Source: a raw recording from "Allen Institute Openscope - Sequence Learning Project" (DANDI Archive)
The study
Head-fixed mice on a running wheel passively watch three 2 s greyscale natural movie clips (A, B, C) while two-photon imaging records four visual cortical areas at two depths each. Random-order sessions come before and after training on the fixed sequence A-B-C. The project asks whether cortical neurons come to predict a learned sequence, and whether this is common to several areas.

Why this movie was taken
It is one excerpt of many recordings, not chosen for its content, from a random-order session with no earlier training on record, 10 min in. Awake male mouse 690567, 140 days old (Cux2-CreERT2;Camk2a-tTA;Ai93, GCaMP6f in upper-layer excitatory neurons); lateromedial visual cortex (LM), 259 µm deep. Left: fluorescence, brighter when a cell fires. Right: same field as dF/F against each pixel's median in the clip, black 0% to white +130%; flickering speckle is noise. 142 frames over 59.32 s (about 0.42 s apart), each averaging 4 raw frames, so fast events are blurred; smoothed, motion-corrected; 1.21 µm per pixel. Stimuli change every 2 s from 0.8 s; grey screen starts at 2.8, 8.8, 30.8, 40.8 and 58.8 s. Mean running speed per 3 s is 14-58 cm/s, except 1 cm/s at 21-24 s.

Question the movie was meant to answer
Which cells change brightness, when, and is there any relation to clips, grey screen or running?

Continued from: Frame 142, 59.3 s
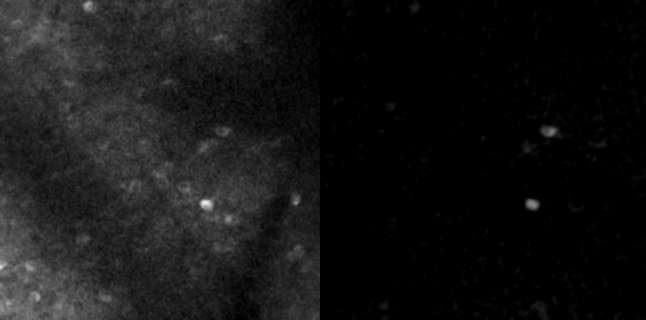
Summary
Upper-layer LM excitatory neurons receive V1, feedback and modulatory input. Spiking admits calcium, which GCaMP6f reports with a lag of several hundred milliseconds. Throughout this minute the population fired sparsely: a few somata brightened, usually for one to two seconds, then others took over. Strong bursts also lit dendrites (vessel-side neuron 4.2 and 42.1 s, top-edge neuron 12.6 and 55.5 s, lower-left neuron 20.6-23.1 s), which faded before the somata, probably because thin processes clear calcium faster.

Much of this turnover follows the clips. Three neighbouring central neurons fired in sequence about 1.0-1.8 s into most showings of C, which is why they dominated at 34.1-38.7 s, when C ran three times in a row. A neuron below and left of centre fired late in B, an upper-right one early in A, and a right-central one early in every grey screen. Other cells fired once or unpredictably. Grey thinned activity without silencing it. Diffuse signal, probably neuropil, rose about 5-8% early in B, less in C, and fell below its median in A and grey.

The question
Largely answered for which cells, when and clips; only weakly for running. Of the 70 strongest somata, 24 were tied to clip identity and phase more than expected from shuffled clip labels (p<0.05; three or four expected by chance). The middle central neuron exceeded 50% dF/F late in seven of eight C showings, and the late-B neuron exceeded 40% in seven of nine B showings. The upper-right neuron rose early in eight of nine A showings, and the right-central one in all five grey periods. Reliability is incomplete: in the last C only one of the central trio fired strongly. Running was nearly constant, so it cannot explain the turnover. The one B overlapping the pause (20.8-22.8 s) gave a weak diffuse rise (about 2%) and no late-B response in that neuron, consistent with lower gain at rest, but it is a single trial. One lower-left neuron burst strongly through the pause, having started before it. Learned prediction cannot be assessed here.

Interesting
First, the vessel-side neuron burst in the two grey periods that followed clip A (from 3.8 and 41.7 s), in none of the three that followed B or C (the last seen for only half a second), and not when A led into another clip. It might signal the offset of A into grey, delayed by about 1 s. Confidence is low with two events; average its response over all grey periods in the session, sorted by preceding clip.

Second, the adjoining central neurons fire in a stable order within C. Staggered tuning to the clip under common input, or recurrent connections, could explain this. The order is clear, although neuropil contamination could inflate the overlap; the cause is unknown. Test trial-by-trial correlations after neuropil subtraction, then single-cell photostimulation.

Third, the diffuse signal follows clip identity. It scales with local brightness, which argues against screen light reaching the detector, and the lower left lags the rest at the end of each B, which argues against chance tilt. The order B above C above A also appears in the same mouse in LM eight days later and in area AM. V1 neuropil is visually driven and more reliable than nearby somata [PMC5519560]. Confidence is high for the pattern and moderate for neuropil as its source; an activity-independent second fluorophore or labelled V1 axons would test it.

